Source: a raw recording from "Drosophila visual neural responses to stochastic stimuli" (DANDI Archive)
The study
The authors manipulate ion channel expression in single neuron types of the Drosophila motion-detection circuit and ask how the timing of excitatory and inhibitory signals sets the speed tuning of motion detection. Two-photon imaging is done in the optic lobe of living flies viewing visual stimuli.

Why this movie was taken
It is one of many recordings collected to compare activity in manipulated and control flies; it was not chosen for what it shows and may be uneventful. This female fly carries RNAi against the calcium channel cacophony in CT1, an inhibitory amacrine cell. The single panel shows GCaMP6f fluorescence in CT1 lobula terminals, brighter when calcium rises (930 nm excitation). The clip is an excerpt, raw frames 8689-9468 of 11577, with 4 averaged per frame: 195 frames, about 0.31 s apart, 0 to 59.69 s, timed from the stated 13 Hz rate (the series header says 3 Hz, taken to be an error). Averaging hides faster changes. The stimulus during the clip is not stored; horizontal stripes or uniform flicker are probably stray stimulus light. Stored frames appear already motion-corrected, so black margins or jumps can occur. Contrast is fixed within this movie but differs between movies; bleaching is uncorrected, scale is unrecorded, and the picture may be rotated or mirrored.

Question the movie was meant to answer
Does calcium in the CT1 lobula terminals of this RNAi fly change over the clip, and if so, where, when and how fast?

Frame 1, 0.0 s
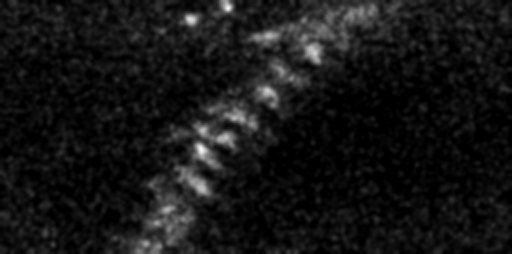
The row of bright patches is a band of lobula terminals belonging to CT1, a single giant amacrine cell whose arbor serves the whole optic lobe. From other work, CT1 places one terminal in each visual column of both the medulla and the first lobula layer. The thin neurites linking terminals isolate them electrically, so each behaves much like a small local neuron. In the lobula, OFF-pathway cells such as Tm1 and Tm9 excite the terminals when their point in space darkens, and CT1 supplies GABA to T5 dendrites, helping make T5 direction selective. Calcium entering through voltage-gated channels both drives release and is what GCaMP6f reports. RNAi against cacophony, the pore-forming subunit of the presynaptic Cav2-type channel, should reduce or reshape that entry; how much channel remains here is unknown.

Several terminals in the middle of the band are distinct, separated by dimmer gaps, consistent with column-by-column compartments, while toward both ends they blur together, probably where the plane cuts the layer obliquely. Their brightness differs, but one frame cannot separate calcium from indicator level or focus, so this is only a starting reference. Two compact spots off the band may be CT1 neurites or other labelled structures.

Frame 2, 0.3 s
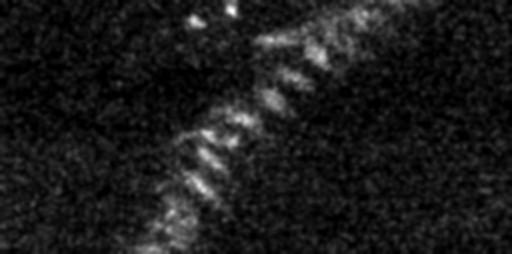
The CT1 terminals show no convincing calcium change over this first third of a second. The same terminals stay lit, and the band does not brighten or dim as a whole. The terminals and the two off-band spots shift together by a fraction of a terminal's width, which points to the brain moving slightly, with a small change in focus.

One mid-band terminal loses its bright crescent and looks more even, while its neighbours appear longer across the layer. Without a lasting rise or fall, such reshaping is better explained by motion and low photon counts than by local calcium entry. The elongated profiles fit terminals that extend through the depth of the lobula layer, one beside another.

GCaMP6f typically rises within about a tenth of a second and decays over several tenths, so a strong response shared by many columns should have been detectable here. Small or brief signals could still be hidden, and this interval says nothing about how much cacophony remains.

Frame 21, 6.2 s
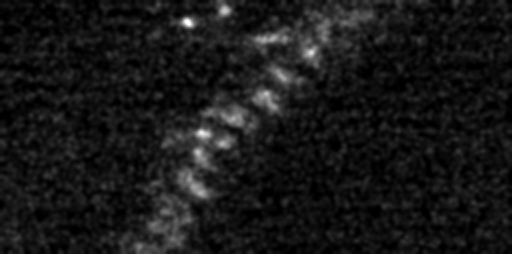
Calcium in the CT1 terminals probably falls together early in this interval and then stays low. Most distinct terminals and both blurred ends are brightest near 0.9 s, dim by roughly a fifth by about 2.5 s, and hold that level through 6.2 s. The drop is shared along the band, with no sequence from column to column, and takes about a second, which suits calcium entry easing while pumps clear the remainder and GCaMP6f follows. Individual terminals still brighten, dim and change outline from moment to moment, which is better explained by small brain movements, focus and photon noise.

Faint horizontal striping fills the background from 1.5 s to 6.2 s, starting as the terminals fade. Stray display light probably causes it, so the fly may be viewing a display whose state changed then. The background is no brighter on average while striped, so this light does not explain the terminals' level. One pairing cannot show that the display withdrew OFF-pathway drive. The persistent glow probably reflects indicator level and resting calcium, and says nothing about how much cacophony remains.

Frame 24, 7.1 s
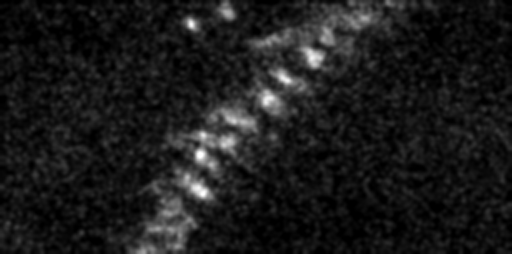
Calcium rises abruptly in the CT1 terminals, together in every distinct column. The band starts to brighten at 6.5 s and by 6.8 s is about 40% above its preceding level, which it holds at 7.1 s. Terminals on both sides of the broad one and both blurred ends gain within the same 0.6 s, so a drive shared by many columns fits better than spread along the arbor. Calcium presumably enters through remaining cacophony or other channels, and GCaMP6f is fast enough to follow.

Focus contributes little. Terminals change outline as they brighten, but the thin process beside the far end keeps its level, and the off-band spots flicker up at 6.8 s and are back near their earlier brightness by 7.1 s.

The background striping vanishes at 6.5 s, in the very frame where the rise begins. The display probably changed state then, and darkening or the start of motion could excite CT1 through Tm9 and Tm1, but what was shown is unknown.

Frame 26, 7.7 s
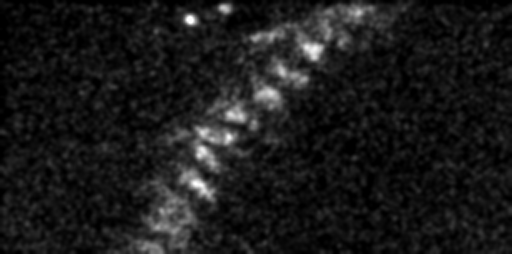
The CT1 terminals hold the calcium rise that began at 6.5 s. At 7.4 to 7.7 s the band stays about a third or more above its earlier level, so calcium entry continues to balance clearance across many columns. Several mid-band terminals lose their compact cores and look more even or split, but their overall brightness is kept, and the terminal nearest the blurred far end and the one two columns along remain bright.

That reshaping is movement. The whole band and the off-band spots shift together by a fraction of a terminal, and the spot away from the image edge brightens while the one at the edge dims, as expected if the imaging plane moved slightly through the tissue. The two spots trade light without changing much in total, so they cannot explain a level shared by every terminal. The striping stays absent, consistent with one continuing display state. No column-to-column sequence appears, and this interval does not reveal how much cacophony remains.

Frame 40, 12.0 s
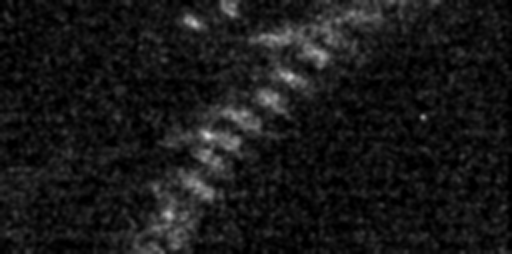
Calcium in the CT1 terminals peaks and then falls together across the columns. The band is brightest at 8.3 s, about 45% above its level before the rise, is back halfway by about 9.2 s and reaches the low level at 10.5 s, where it stays through 12.0 s. The terminal nearest the blurred far end lags, staying bright to 9.8 s before it too dims, and the one two columns along flares briefly at 10.2 s. The fall takes about two seconds, longer than GCaMP6f decay alone, so calcium entry probably tapered off while pumps cleared the rest.

Defocus is not the main cause: the thin process beside the far end keeps its brightness while the terminals dim.

Background striping is absent during the decline and returns only at about 11.4 s, when the terminals are already low. The response therefore fades within the display state that accompanied it, and was not ended by the return of the stripes. Adaptation in the OFF pathway or a short stimulus could explain that; both are guesses.

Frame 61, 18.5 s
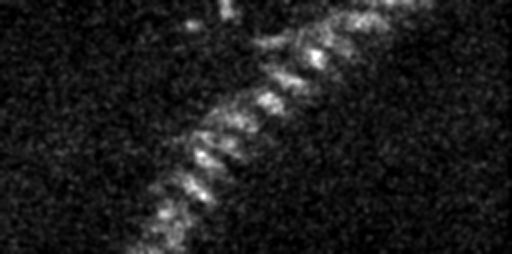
Calcium in the CT1 terminals rises again across many columns after a long low stretch. The terminals flicker without a lasting gain through 16.3 s, climb between 16.6 and 17.8 s, and remain bright at 18.5 s, about 40% above the low level and close to the height reached at 8.3 s. The terminals near the far end, the broad mid-band one and those beyond it gain together, so a shared drive fits best. One small terminal beside the broad one fades after 17.5 s while its neighbours hold, perhaps because it is slipping out of the plane.

The thin process beside the far end does not brighten, so neither better focus nor a general gain in detected light accounts for the rise.

Background striping, present from 11.4 to 16.3 s, is gone at 16.6 s, just as the rise starts. This repeats the pairing at 6.5 s, about 10 s later, and supports a display change exciting CT1 through its OFF-pathway inputs; whether darkening or motion did so is a guess. Enough calcium entry remains, through residual cacophony or other channels, to give a modest shared response.

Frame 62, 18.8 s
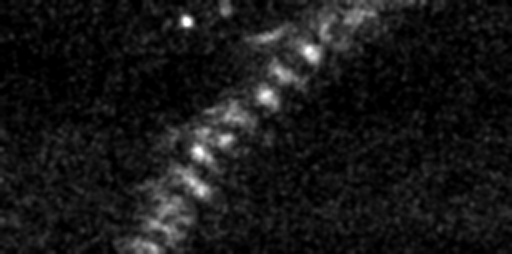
The CT1 terminals show no clear new calcium change in this third of a second, and the modest shared elevation neither grows nor clearly ends. The terminal nearest the blurred far end and one two columns along the band keep bright cores, while the terminal between them dims and shortens and the blurred far end softens. Such a mixed result does not look like a common rise or fall in OFF-pathway drive.

The brain probably moved instead. The whole band and the off-band structures shift together by a fraction of a terminal, several elongated terminals become compact, and the thin process beside the far end tightens. One off-band spot turns sharp and bright as the other dims toward the edge of the imaged area, with little change in their summed light, as expected if the focal plane now cuts them differently. Either spot alone is therefore a poor control for detected light.

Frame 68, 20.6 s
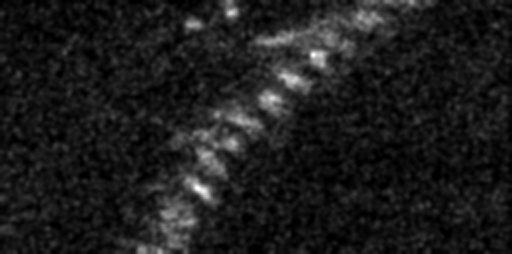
Calcium in the CT1 terminals falls back across many columns. The band holds its raised level through 19.4 s, loses most of the rise by 20.0 to 20.3 s, and recovers only partly at 20.6 s, about three seconds after the climb was complete. Terminals along the whole band dim together, so shared drive probably weakened while pumps cleared calcium. The striping is still absent, so as in the first response the decline comes without a visible change of display state. Outlines change from compact to elongated and back, so movement adds to the flicker, including the rebound at 20.6 s. Neighbours do not change in sequence, so nothing suggests activity crossing from column to column.

At 19.4 s a faint strand seems to join the two off-band spots, supporting the idea that they are parts of one fine neurite cut at different depths. That would explain why they trade brightness as the brain shifts, with the one away from the image edge dimming and the one at the edge brightening by 20.6 s. The link is seen only briefly, so their identity as CT1 remains a guess.

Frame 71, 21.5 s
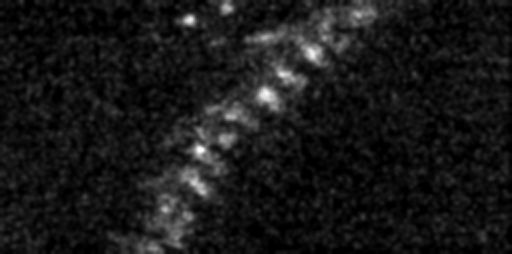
The CT1 terminals have returned to their low calcium level, ending the response that began at 16.6 s. At 20.9 and 21.2 s the band is back where it was before that rise, and most distinct terminals have lost their bright cores. At 21.5 s several are compact and bright again, most strongly the one two columns from the terminal nearest the blurred far end.

A single bright frame is within the flicker, so I would not call it a new response. Outlines blur and sharpen as the cores go and come back, and the band shifts slightly, so movement through the focal plane is the simpler reading. The raised state has therefore lasted about three to four seconds, too long for GCaMP6f decay after a brief entry, which suggests that calcium entry was sustained and then tapered.

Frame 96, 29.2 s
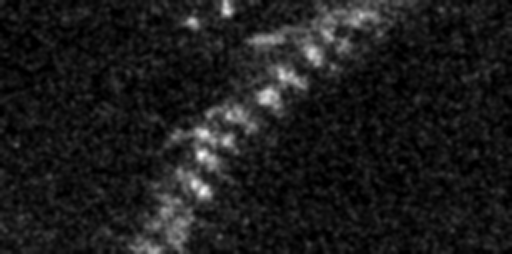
Calcium in the CT1 terminals stays low for about five seconds and then rises abruptly across the columns. From 21.8 to 26.5 s the band sits at the level it had before each earlier rise, with flicker such as the bright terminal nearest the far end at 23.7 s. It then climbs between 26.5 and 27.1 s to about a third above that level and holds most of the gain through 29.2 s. Terminals along the band gain within the same 0.6 s; the broad mid-band terminal gains least, and some profiles elongate, so focus still adds local differences.

Background striping returns at about 21.8 s, lasts through 26.5 s and is gone at 26.8 s, when the rise begins. This is the third such pairing, after 6.5 and 16.6 s, so a display change about every 10 s probably drives CT1 through shared OFF-pathway input. Whether the stripe-free state is darker is unknown. Calcium entry, through residual cacophony or other channels, clearly remains possible in these terminals.

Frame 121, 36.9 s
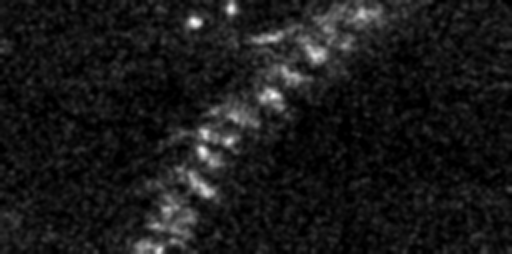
Calcium in the CT1 terminals falls back to its low level, and a new rise is only beginning as the interval ends. The band dips near 30.2 s, rebounds at 31.1 to 31.4 s, and drops to the low state by 32.0 s, where it stays, lowest at 34.5 s. The slightly brighter frames at 35.7 and 36.0 s do not last, and at 36.6 s the terminals are low again before most gain at 36.9 s. The off-band spot away from the image edge brightens at 34.2 s while the one at the edge fades, so the plane moved then without lifting the terminals, a useful sign that such shifts alone do not mimic a response.

Background striping returns at 31.7 s, as the last of the previous response disappears, persists through the low state and is gone at 36.9 s. Stripe loss at 6.5, 16.6, 26.8 and now 36.9 s coincides each time with brightening terminals. A regularly repeating display change therefore probably drives many columns through common OFF-pathway input, though its content is unknown.

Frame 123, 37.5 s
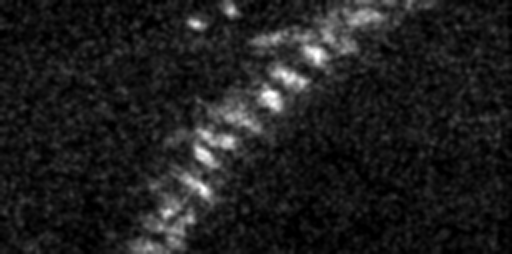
Calcium in the CT1 terminals rises steeply across all the distinct columns, extending the brightening that began at 36.9 s. By 37.5 s the band is about half again as bright as in the preceding low state, already more than the earlier responses reached. The second terminal from the far end is still dim at 37.2 s and nearly doubles by 37.5 s, a speed GCaMP6f can follow, while the closely spaced terminals past the broad one have made most of their gain by 37.2 s. Columns on both sides of the broad terminal rise within the same 0.6 s, so shared OFF-pathway drive fits better than spread from column to column. The broad terminal gains too, though less.

Focus explains this poorly: the thin process beside the far end keeps its brightness and becomes more diffuse, and the off-band spots do not brighten while the terminals gain. The striping stays absent. Enough calcium entry apparently remains despite the RNAi, though its channel is unidentified.

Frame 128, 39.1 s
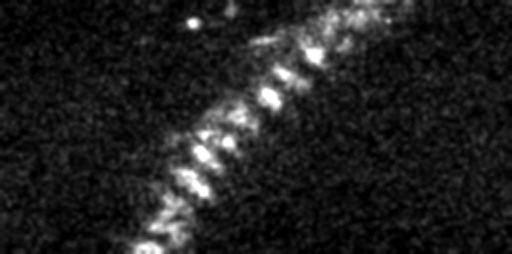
Calcium in the CT1 terminals keeps climbing and gives the largest shared rise so far. The band levels off just above its 37.5 s brightness through 38.2 s, climbs slowly to 38.8 s, then jumps at 39.1 s to about twice its low level. The closely spaced terminals past the broad one, the next column along and the blurred end beyond them gain most in this second step. The broad mid-band terminal joins in strongly, also reaching nearly twice its low level, so it is driven like the others but with its main gain later.

The terminals nearest the far end had risen earlier and now add less. The steps differ between groups of columns, but no orderly sequence runs along the band, so common OFF-pathway drive still fits best, with calcium entry outpacing clearance for about two seconds since 36.9 s. The striping is absent and the background is unchanged, so stray light does not explain the gain. The plane shifts at 38.8 to 39.1 s, since one off-band spot tightens while the other fades, but their summed light and the thin process barely change. The RNAi therefore probably leaves some calcium entry route working.

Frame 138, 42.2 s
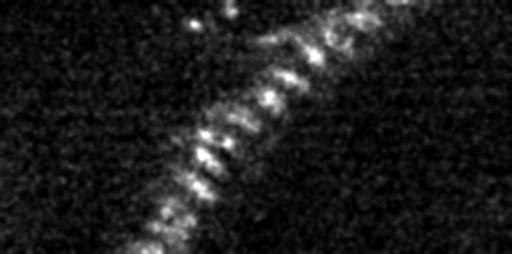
Calcium in the CT1 terminals holds its peak for about a second and then eases, gradually and unevenly. From 39.1 to 40.3 s the band stays at about twice its low level, with the terminal two columns from the far end brightest at 40.3 s. The broad mid-band terminal and the blurred end beyond the closely spaced terminals soften first. All terminals dip at 40.9 to 41.2 s and rebound at 41.5 to 41.8 s, then drop at 42.2 s, when the terminal two columns from the far end loses some of its core. Calcium entry kept up for several seconds, well beyond GCaMP6f decay, and is now probably tapering as OFF-pathway drive weakens.

Background striping returns at 41.8 s, just before the drop. The display may have changed state there, as it did near 31.7 s when an earlier response ended. The dip and rebound before it are probably movement, as the off-band spots again change.

At 41.5 s the thin process appears to run into the terminal nearest the far end, so it is probably a CT1 neurite feeding that column. It hardly brightens while that terminal nearly doubles, which suggests that calcium rises mainly in the terminals.

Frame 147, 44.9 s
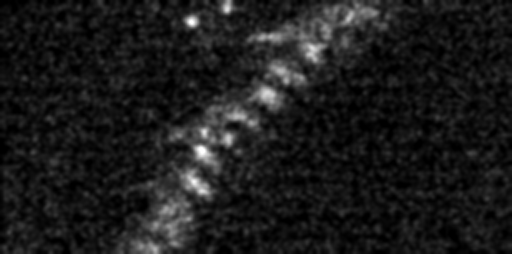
Calcium in the CT1 terminals keeps falling after the peak that ended near 40 s. The decline is steady across the band, so that by 44.9 s about three quarters of the rise is gone, though the terminals are still about a quarter brighter than in their low state. The three terminals nearest the far end hold bright cores through 43.1 s and then soften, while both blurred ends lose their brighter patches by about 44.0 s. The closely spaced terminals past the broad one dim too, though the next two columns keep compact cores, so the fall is shared but unequal.

Defocus contributes at 43.7 s, when outlines blur, and at 44.0 s one off-band spot flares as the other fades. Yet the thin process keeps its level throughout, which favours calcium entry tapering while pumps clear the remainder. The fall takes several seconds, far longer than GCaMP6f decay, so entry did not simply stop.

Striping persists through this decline, having returned at 41.8 s. The fall after its return fits a display state that withdraws OFF-pathway drive, but the cause remains unproven.

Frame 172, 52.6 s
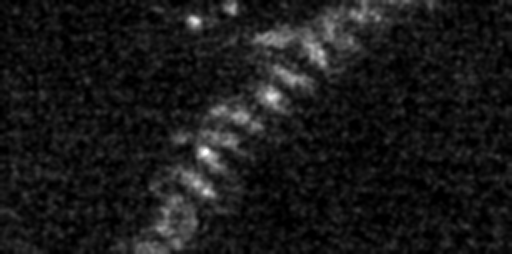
Calcium in the CT1 terminals finishes its slow decline and then shows another modest shared rise and fall. The band falls to a minimum at 46.5 to 46.8 s, then climbs by about a fifth to a maximum at 47.7 to 48.0 s. The terminals nearest the far end, the broad one and the closely spaced ones past it all gain. The raised level flickers through 50.5 s and is lost by 51.1 s, so the event lasts about four seconds. It is much smaller than the peak near 40 s, and it starts from a level not yet back to baseline.

Background striping disappears at 46.5 s, shortly before the rise, and returns at about 52.0 s with the terminals low. This is the fifth loss of striping followed by brightening, which strengthens the case for a repeating display change acting through shared OFF-pathway input.

Movement reshapes individual profiles. A small terminal beside the broad one drops out after 48.3 s and does not return, and a ring-like profile appears beyond the closely spaced terminals at 52.6 s, probably an arbor cut at a new depth.

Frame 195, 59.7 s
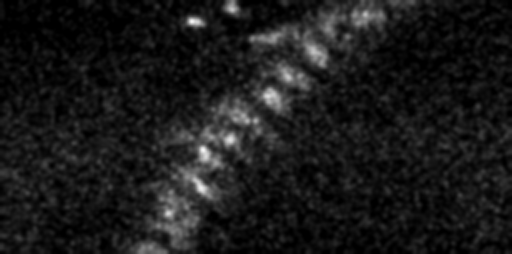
The CT1 terminals stay low for several seconds and then show one more modest shared calcium rise before the clip ends. The band sits near its baseline from 52.9 to 56.9 s, with only flicker, then climbs from 57.2 s to about a quarter above that level at 57.8 s. Terminals near the far end, the closely spaced ones past the broad one and both blurred ends gain together; the broad terminal gains least. The level holds through 58.5 s, has largely fallen back by 59.1 s and flickers slightly above baseline at 59.7 s. The ring-like profile has already broken into patches by 53.8 s, which supports a change in depth through the arbor.

Background striping vanishes at about 56.6 s, and the rise follows within a second. This makes six rises about 10 s apart, each at or shortly after the loss of striping. A repeating display change driving many columns through OFF-pathway input is therefore the best explanation, though its content is unknown.

The 36.9 to 45 s event remains much the largest and is the best evidence for calcium entry. Some entry route survives the RNAi, but without the stimulus record and matched control flies, the effect of cacophony loss cannot be judged.

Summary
CT1 is one giant inhibitory amacrine cell, and from other work its lobula terminals act as nearly separate columnar units. In the lobula Tm9 and, with fewer synapses, Tm1 drive them [PMC6338461], and they respond positively to OFF and negatively to ON stimuli [PMC8371135]. Calcium enters through voltage-gated channels, and GABA release shapes T5 direction selectivity. RNAi against cacophony should weaken that entry.

Here the same columns stayed visible, with flicker from movement, focus and photon noise; one small terminal beside the broad one faded. Over that flicker, calcium rose together across the band six times, from about 6.5, 16.6, 26.8, 36.9, 47 and 57 s. Five rises were modest, about 20 to 40% on average above the level before them, and fell back within about two to four seconds. The fourth was far larger: the terminals reached about twice their low level at 39.1 to 40.3 s and then declined to about 46 s. Brightness had also started slightly raised and fell by 2.5 s. The resting level was nearly the same throughout, so bleaching was minor.

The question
The movie answers it. Calcium changes in nearly all terminals together, with no wave along the band. Rises take about 0.6 to 1.3 s, except the largest, which climbs for about two seconds in steps, holds for about one and takes about five to six to decline. The thin process stays nearly constant and the two off-band spots merely trade light, so focus does not explain the rises.

Faint background striping, probably stray display light, switches on and off about every 5 s, and each rise begins as it disappears or within about a second. The average background does not change, so light leak is not the cause. A repeating display change acting through shared OFF-pathway input is therefore likely, but whether the screen darkened, moved or changed otherwise is not recorded. Faster responses could be hidden by averaging. Two other RNAi clips were also brighter overall in stripe-free periods and three control clips showed no consistent relation, but their stimuli are unknown, so the cacophony RNAi effect cannot be judged. Some calcium entry clearly survives.

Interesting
1. One response is about three times larger than the other five, though the striping cycle looks the same each time. The displayed pattern, such as its speed, contrast or direction, may have differed, or the fly's state may have changed. Confidence in the size difference is high and in the cause low; matching the stimulus log to each cycle would test it.

2. The modest responses have mostly faded before the striping returns, so CT1 input may adapt or the effective stimulus may be brief. The large response instead starts its final decline when striping returns. Both outlast GCaMP6f kinetics, so calcium entry or its clearance is slow. Confidence is moderate; timed OFF steps of different lengths, in RNAi and control flies, would separate these.

3. At the peak the terminals roughly double while the thin process that appears to run into the one nearest the far end gains only about a tenth. Calcium may be confined to terminals, as expected of electrically isolated compartments with channels near release sites. Confidence is low to moderate, because the process could hold little indicator or lie partly out of plane; a calcium-independent marker and a structural image stack would test it.

